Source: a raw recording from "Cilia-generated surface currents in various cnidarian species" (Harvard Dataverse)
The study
The authors filmed live cnidarians of many groups (corals, anemones, octocorals, hydrozoans, jellyfish and others) after applying a concentrated suspension of fluorescent beads, to trace any water movement along the body surface. There are usually three specimens or colonies per species, with no recorded treatments or controls.

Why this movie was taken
It is one raw recording of this survey, not chosen for what it shows. The animal is a sea pen, an octocoral with polyp-bearing leaves; its orientation is unknown. Beads (63-75 µm) appear as pink, red or orange dots, and glow makes them look larger than they are. Cilia are not labelled. The lighting is listed as red fluorescence but appears to be white light. Other objects in view may be substrate, dish or tools. The time of bead application is not recorded. The movie has 300 frames, 0.1001 s apart, covering 13.0 to 42.9 s of a 78 s video; one frame in 3 was kept and the image was shrunk 4.50x. The µm/pixel scale is unknown. Beads can also move by sinking, leftover flow from application or the animal's own movements, and can stick in mucus; whole-view shifts and focus or brightness changes can come from the camera or operator.

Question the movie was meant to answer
Do beads move along the surface of this sea pen, and if so where, in which direction and how fast?

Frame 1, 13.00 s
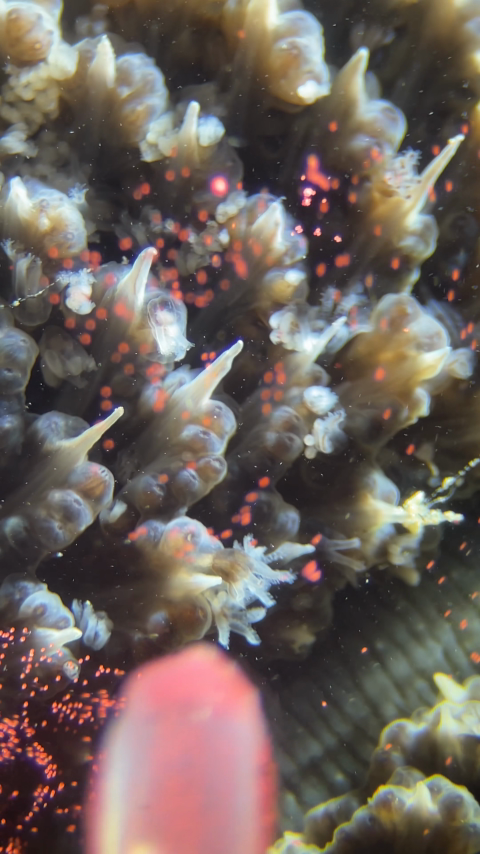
The sea pen is a colony whose many polyps share one body, and here most feeding polyps (autozooids) along its leaf margins are drawn in. They sit as rounded, translucent mounds beside pale pointed spines, which in this genus are projecting bundles of calcite sclerites that stiffen the leaf and shield the polyps. A few polyps are at least partly out, most clearly one near the blunt, out-of-focus object, with its fringed (pinnate) tentacles spread; a neighbour holds its tentacles bunched.

In octocorals generally, expanded autozooids catch particles on eight pinnate tentacles, while cilia in the pharyngeal groove, especially in specialised siphonozooids, drive water into the shared gastrovascular canals. Whether cilia on the outer epithelium also carry water and mucus along the leaves, as in many stony corals, is what the beads test.

Beads already lie over or among the polyp mounds, and a dense crowd sits beside the blunt object, probably the applicator, so delivery is probably recent or still under way. Early bead motion could therefore be leftover flow or sinking. Persistent, directed travel close to the tissue would favour cilia, whereas beads held in place could be resting or stuck in mucus. This single frame cannot yet show transport.

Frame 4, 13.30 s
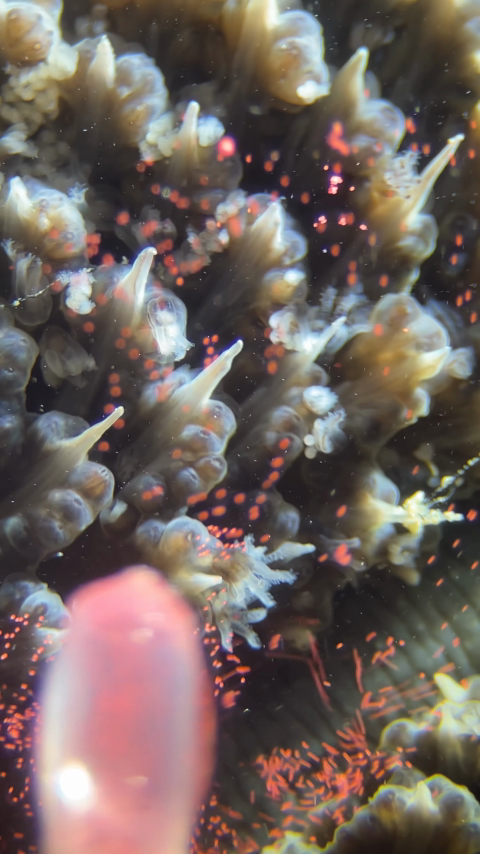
The water around the colony is being driven from outside: the applicator is discharging beads, which confirms that delivery is still under way. Beads beside its tip draw out into long, curving streaks, the longest many bead widths within one exposure, and a dense swarm now spreads over the ribbed surface toward the neighbouring leaf. Such abrupt, swirling motion fits a jet and its eddies, not a ciliated epithelium, which would carry beads more steadily along the tissue.

Farther up the colony, beads above the polyps shift in a broadly shared direction, away from the applicator, while the polyps and spines stay in place. That is probably the same pulse spreading through the water, so it cannot yet be credited to cilia.

The expanded autozooid beside the tip keeps its pinnate tentacles spread as beads arrive among them. It shows no clear withdrawal, but 0.3 s may be too short for muscular retraction. The momentary smearing of the whole view is a camera or dish jolt, not contraction.

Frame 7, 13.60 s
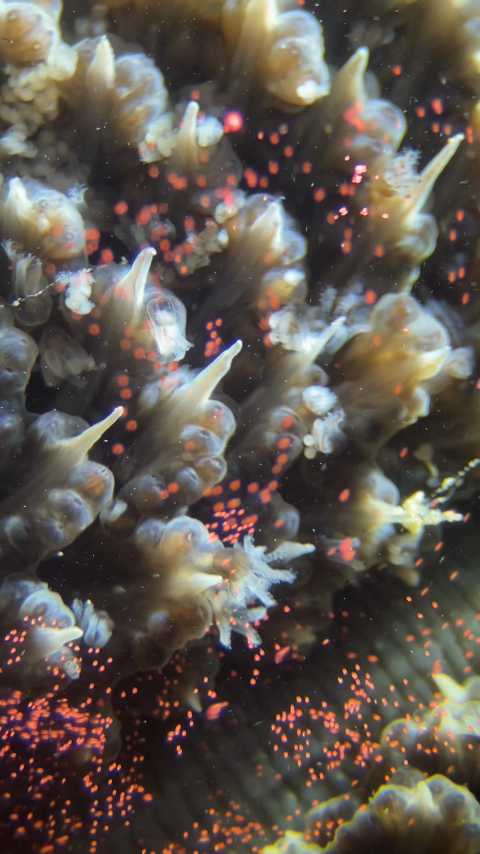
The colony sits in water that is rapidly losing the applicator's push. As the tip withdraws, the long bead streaks over the ribbed surface shorten within about 0.2 s to near-round dots. That is expected when a jet's momentum is lost to viscosity and mixing, so the fastest motion was imposed. Slower drift remains: beads over the polyps farther up still move away from the delivery site, while a clump just below the expanded autozooid creeps the opposite way, toward the retreating tip. These opposing paths suggest leftover circulation or the applicator's wake, although weak ciliary transport could be hidden beneath it.

The expanded autozooid keeps its pinnate tentacles spread with beads among them, so the pulse has still provoked no visible withdrawal. The withdrawing tip uncovers the neighbouring polyp beside a spine, its tentacles bunched just as they were at 13.0 s before the tip covered it. This pulse therefore did not visibly make it bunch; any earlier trigger lies outside the movie. A dense bead patch now lies near it, a useful place to watch for transport once the water settles.

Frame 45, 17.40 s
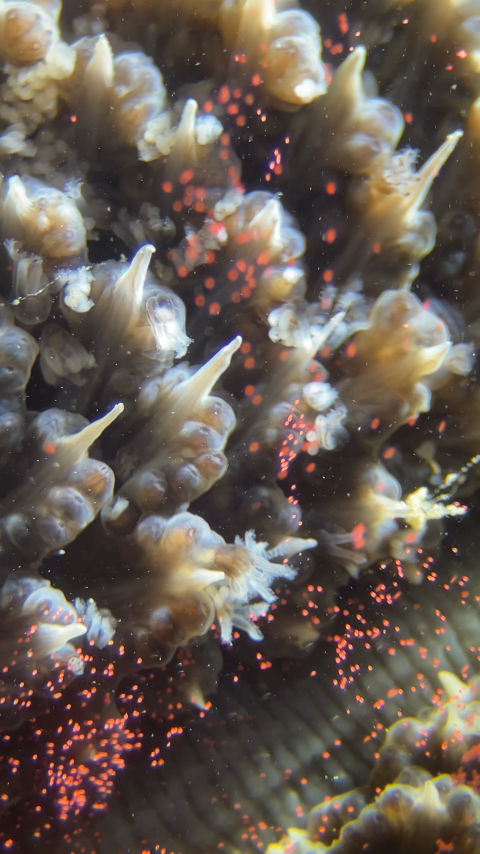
The leaves shift by only about one or two bead widths, but beads keep travelling over the colony after the applicator has gone, in streams that are coherent only locally. Over the ribbed surface, which floors the trough between two leaves, the swarm runs mainly up the trough and slows sharply, from about four bead widths per second near 14.6 s to under two by 16.6 s, as expected when injected momentum decays. The dense patch near the bunched polyp swirls at two to three bead widths per second: its inner part drifts outward while its far side runs back. That fits an eddy left by the applicator, not a ciliated surface carrying beads one way.

Between the polyps, the clump above the expanded autozooid climbs the colony, slowing as it draws out into a narrow file. Beads over the upper polyps and a small file between the leaves travel faster and do not slow yet. These streams are compatible with ciliary transport, but leftover eddies channelled and sheared between leaves would look similar.

The autozooid stays expanded, so these beads still trigger no visible withdrawal. Most nearby beads pass on, but one remains at a tentacle tip and a cluster shifts little beside another polyp's thin tentacles, perhaps briefly held there. No bead is seen reaching a mouth.

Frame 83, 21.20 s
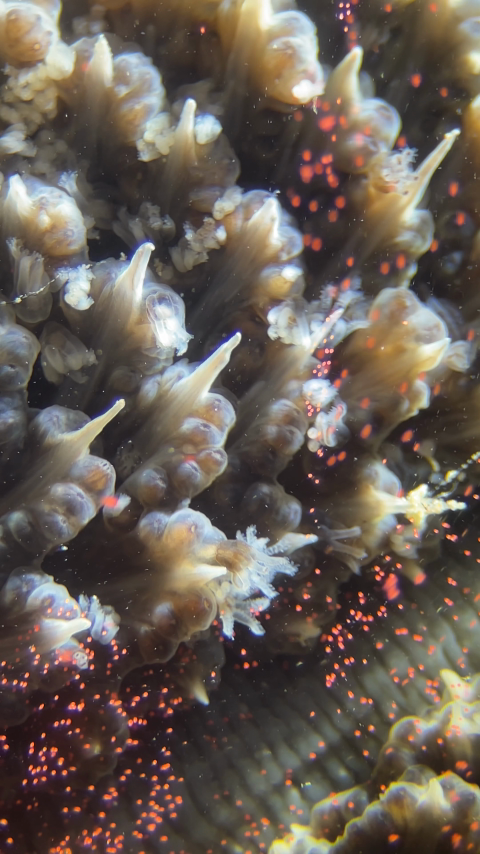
The water between the polyps keeps moving, but not everywhere alike, while the leaves creep by only about one bead width. Defocused beads pass over a polyp mound and drift together up the colony and sideways into the gap before the next leaf, holding about eight bead widths per second. A thin unlabelled fragment travels with them from about 18.7 s, so the water itself is flowing. Between the leaves, by contrast, the narrow file slows as it climbs past a bunched polyp and along its spine. In the trough the swarm has almost stalled, and beads off the small spine drift slowly back toward the delivery site.

A stream that holds speed fits a continuing local drive, such as cilia on leaves or polyps; slowing and back-drift fit leftover eddies. The fast beads probably ride above the epithelium, so slow circulation could explain both.

The cluster beside the thin-tentacled polyp comes away and moves out over the ribbed surface, so it was at most loosely held. The dense patch by the other bunched polyp still moves at about three bead widths per second while it spreads and thins, so mucus is not holding most of it.

The expanded autozooid stays open, with no visible withdrawal or capture.

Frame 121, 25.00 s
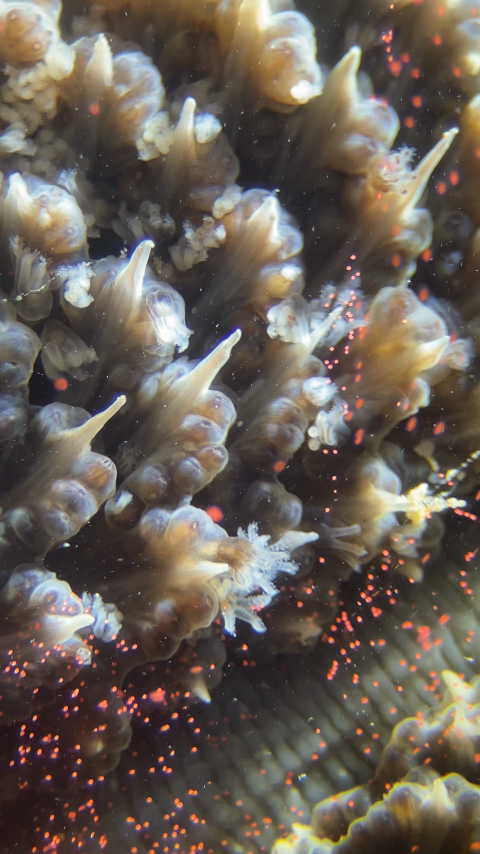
The water over the colony keeps flowing, apparently fastest above the tissue. In the gap, the defocused group keeps moving up the colony at seven to eight bead widths per second. Isolated, defocused beads cross in front of the polyp mounds in nearly parallel sideways paths toward the gap between leaves, slowing slightly over the interval, and another enters from the far side. Sharper beads filing past the bunched polyp climb at about half to two-thirds of those isolated beads' speed and are still slowing, though the file's leading end now extends beyond the spine tip. In the trough, dim beads on the ribbed surface stay put, sharper ones above creep, and the earlier back-drift has ended.

A cilia-driven current would normally be fastest near the epithelium; in black corals, for instance, epidermal cilia make vortices only about 0.25-0.5 mm across beside the tissue (PMC13319206). Faster beads above and resting beads at the surface therefore favour circulation in the dish, although ciliary pumping elsewhere could feed it and bead heights are unknown.

The beads beneath the thin-tentacled polyp hardly advance, while the neighbouring clump keeps travelling outward over the ribbed surface. The expanded autozooid stays open; a few beads remain at a tentacle, probably adhering, with no visible transfer to the mouth.

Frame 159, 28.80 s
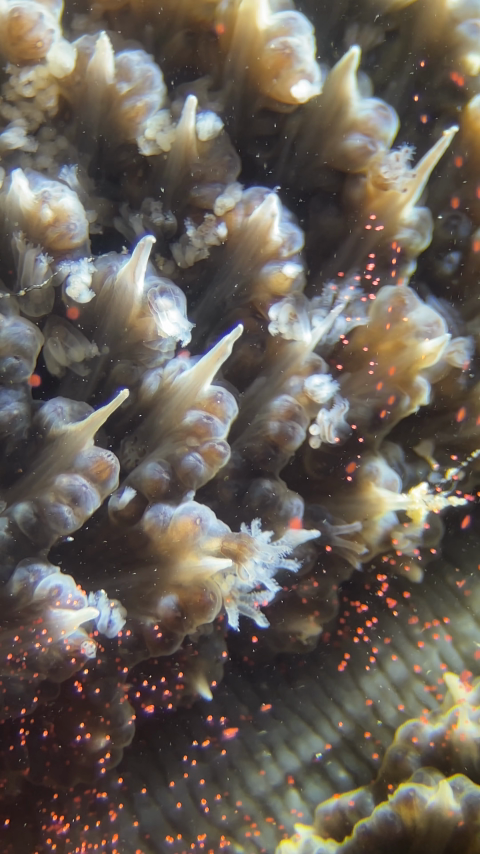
The water in the trough between the leaves begins to move again. Sharp beads over the ribbed surface, nearly still a few seconds ago, now drift outward at one to two bead widths per second from about 27 s, more than 13 s after the applicator left. Meanwhile the leaf carrying the bunched polyp creeps up the colony somewhat faster, by about one and a half bead widths over the interval. Leftover momentum only decays overall, so a renewed flow means that momentum is being redistributed or that something is driving the water: shifting leaves, ciliary or canal pumping, or convection.

Above the colony, one defocused bead crosses over the expanded autozooid at almost constant speed, and its nearly straight path is not deflected by the pinnate tentacles, so it probably rides above them. Two others farther up move faster toward the gap between leaves, while the sharper file creeps past the bunched polyp's spine at about a third of their speed and broadens. That shear still favours broad circulation over cilia dragging the water from below.

By the other bunched polyp, a loose defocused cluster drifts outward past a small spine, while beads on the polyp barely move, probably adhering. The autozooid still holds beads at a tentacle, without visible bending toward the mouth or withdrawal.

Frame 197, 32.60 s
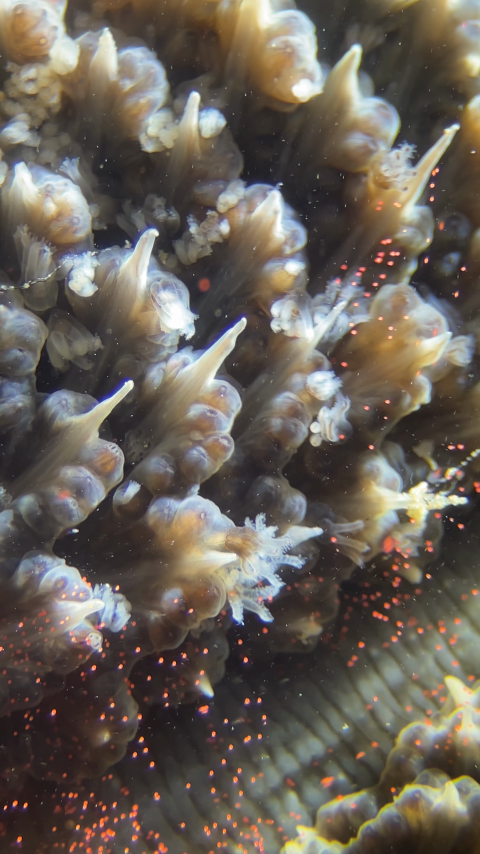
The leaves are creeping apart while the stream in the trough between them strengthens. The leaf margin carrying the bunched polyp moves up the colony by about two bead widths, and the neighbouring leaf shifts sideways and starts to turn the opposite way, so more of the ribbed surface shows. Sharper beads above that surface reach about two bead widths per second, and many individual beads have sped up since 25-28 s. An opening trough might draw water in, or a current might push the leaves; tilt or parallax could also add to the apparent leaf motion.

Higher up, the broad circulation holds steady. The defocused bead that crossed the expanded autozooid continues past its tentacles and over the thin-tentacled polyp with almost no slowing, and two more cross the next leaves on nearly parallel paths, somewhat faster. Near the bunched polyp's spine, the file slows further and loosens, its leading beads strung along the shaft rather than confined to a surface track.

A flow that weakens between polyps but grows in the trough is not simply one fading circulation, though ciliary pumping remains possible but unseen.

Beads on the other bunched polyp and at the autozooid's tentacle stay put, probably adhering; the autozooid shows no withdrawal or transfer to the mouth.

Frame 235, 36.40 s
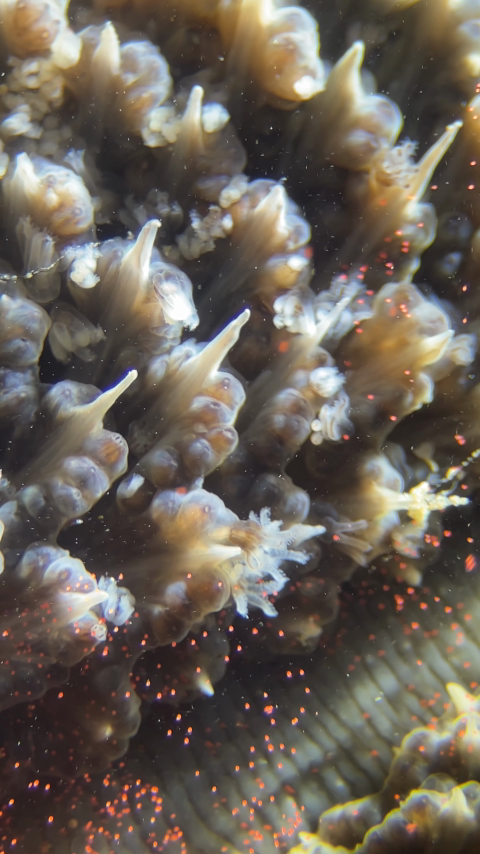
The stream in the trough keeps strengthening more than 20 s after the applicator left, and the leaves beside it keep separating. Sharp beads over the ribbed surface now move at about three bead widths per second and have turned to run up along the trough. Beads close to the neighbouring leaf slow instead, so the current is confined. The leaf with the bunched polyp shifts up the colony by two to two and a half bead widths while the neighbouring leaf moves the opposite way. Simple sliding of the view cannot give opposite motions; flexing or changing water pressure could, as could tilt with parallax.

Above the colony, broad sideways circulation continues: three defocused beads cross different polyps and spines at near-constant, similar speeds on almost parallel paths, undeflected by the spines beneath. They are only about two to three times faster than the trough stream. Matching motion over separate polyps fits one large flow, while the growing trough stream needs either momentum fed down from it or a local source, such as moving leaves or ciliary pumping.

By the bunched polyp's spine, the file's leading beads pass outward beyond the shaft, while those behind lag near the tissue. The expanded autozooid stays open, with no visible withdrawal or transfer of beads to the mouth; the bunched polyps keep their posture.

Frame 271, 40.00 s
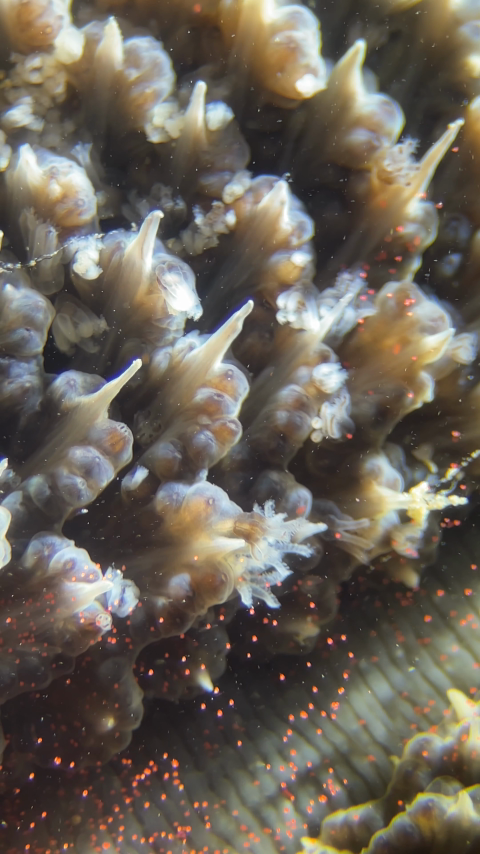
The trough stream levels off while the leaves go on moving apart. Sharp beads over the ribbed surface hold about three bead widths per second along the trough, several times faster than they moved at 25 s, so this flow grew after the applicator left rather than simply fading. It now neither speeds up nor slows much. Above it, a defocused bead crosses the upper mounds of the expanded autozooid's leaf at nearly constant speed, undeflected by the polyps and a little over twice as fast. Water slowed near the colony surface would show that contrast, so these beads still give no sign of a fast ciliary layer at the tissue, although very thin or weak currents could be missed.

Several leaves shift smoothly up the colony by about two bead widths, the neighbouring leaf moves the other way, and polyps nearer the outer edge hardly follow. This unevenness leaves slow flexing possible, whether passive or from muscle and hydrostatic pressure, and an opening trough may help keep its water moving. Tilt and parallax could also contribute to the leaf motion.

Beads on the bunched polyp by the spine move with its tissue, as adhering particles should. The autozooid remains open, with no visible withdrawal or bead transfer to its mouth.

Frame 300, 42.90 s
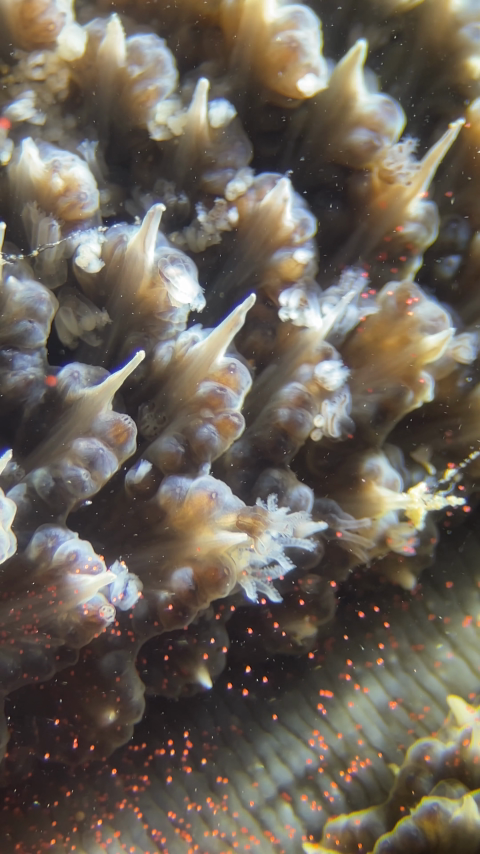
The water over the colony keeps flowing more than 25 s after the applicator withdrew. A new defocused bead crosses the upper mounds at near-constant speed, and another enters farther up. Over the ribbed surface, sharper beads still run along the trough at two and a half to three bead widths per second, easing slightly, while beads beside the bunched polyp's leaf move little faster than the leaf itself. Flow slowed by the tissue would look like this; no fast ciliary stream appears, though ciliary pumping elsewhere could contribute, and very thin or weak currents could be missed.

Several leaves continue their slow, smooth shift, and the neighbouring leaf across the ribbed surface keeps moving the opposite way, so the trough is still widening. Simple sliding of the view cannot explain that. The sea pen may be flexing or slowly changing its water pressure, but tilt, rotation or parallax could still do it.

Beads on the bunched polyp and one near the autozooid's spine move with their tissue, probably adhering. The autozooid remains expanded, with no visible withdrawal or bead transfer to its mouth, so bead transport here is clear but a ciliary cause is not shown.

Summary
This sea pen colony shares one body among many polyps; most autozooids stay drawn in beside sclerite-stiffened spines, while at least one keeps its pinnate tentacles spread throughout. At about 13.0-13.6 s the applicator drives a jet of beads over the colony, and bead streaks shorten quickly as it withdraws. By 17.4 s the surviving currents are local: the swarm in the trough over the ribbed surface has slowed, files climb between leaves, and a patch near a bunched polyp swirls like an eddy. The files slow and the trough falls nearly still by about 23-25 s. From about 27 s the trough flow restarts, reaches about three bead widths per second by 36-40 s, then eases slightly, while defocused beads, probably above the tissue, cross different polyps at steadier and higher speed. The leaves creep throughout, and those on either side of the trough move apart, faster after about 29 s. Most beads leave the polyp mounds, but a few stay, probably adhering. The open autozooid shows neither withdrawal nor transfer of beads to its mouth.

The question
Partly answered. Beads clearly move over the sea pen, but a ciliary cause is not shown. Early motion is the applicator's jet (13.0-13.6 s). Afterward, files travel up the gaps between leaves and slow, while other beads swirl or drift back (13.6-25.0 s). Later, defocused beads move sideways toward the gap between leaves at about six to seven bead widths per second, and sharper beads run along the trough at up to about three (27-42.9 s). Faster travel above and resting or slow beads at the tissue favour circulation over a fast ciliary layer, though bead heights are unknown and thin or weak ciliary currents could be missed. The late strengthening in the trough is not simple decay of the jet. No exact scale exists; if bead images are no smaller than the beads, three bead widths per second is at least about 0.2 mm/s.

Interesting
1. The trough stream strengthens from about 27 to 37 s, long after the applicator left, as the leaves beside it separate; a spine by the open autozooid and one on the neighbouring leaf end about 15% farther apart. Opening leaves may draw water between them. Confidence is high for the speed-up and low for the cause: redistributed circulation, ciliary pumping or convection could do it. In specimen 1, by contrast, beads beside the leaves slowed about fourfold in the 20 s after application. Test: repeat in still water with leaves pinned, and with cilia arrested.

2. Leaves shift slowly and unevenly, up to about twelve bead widths, and the neighbouring leaf goes the opposite way from about 29-33 s. The colony may be flexing or redistributing water through its canals. The other two specimens also show slow, uneven leaf shifts. Confidence is moderate, because tilt or parallax could contribute. Test: a fixed two-angle view with rigid markers in the dish, before and after muscle relaxant.

3. The open autozooid neither withdraws nor visibly feeds as beads reach its tentacles, while a neighbour is already bunched before the pulse covers it. Polyps may set their expansion individually and ignore inert particles. The absence of visible withdrawal is fairly certain; the explanation is a guess. Test: beads with and without prey extract, plus gentle touch.

4. A few beads stay on particular polyps and move with their tissue. Patchy mucus could explain this; confidence is moderate for adhesion, low for mucus. Test: mucus staining and high-magnification tracking.

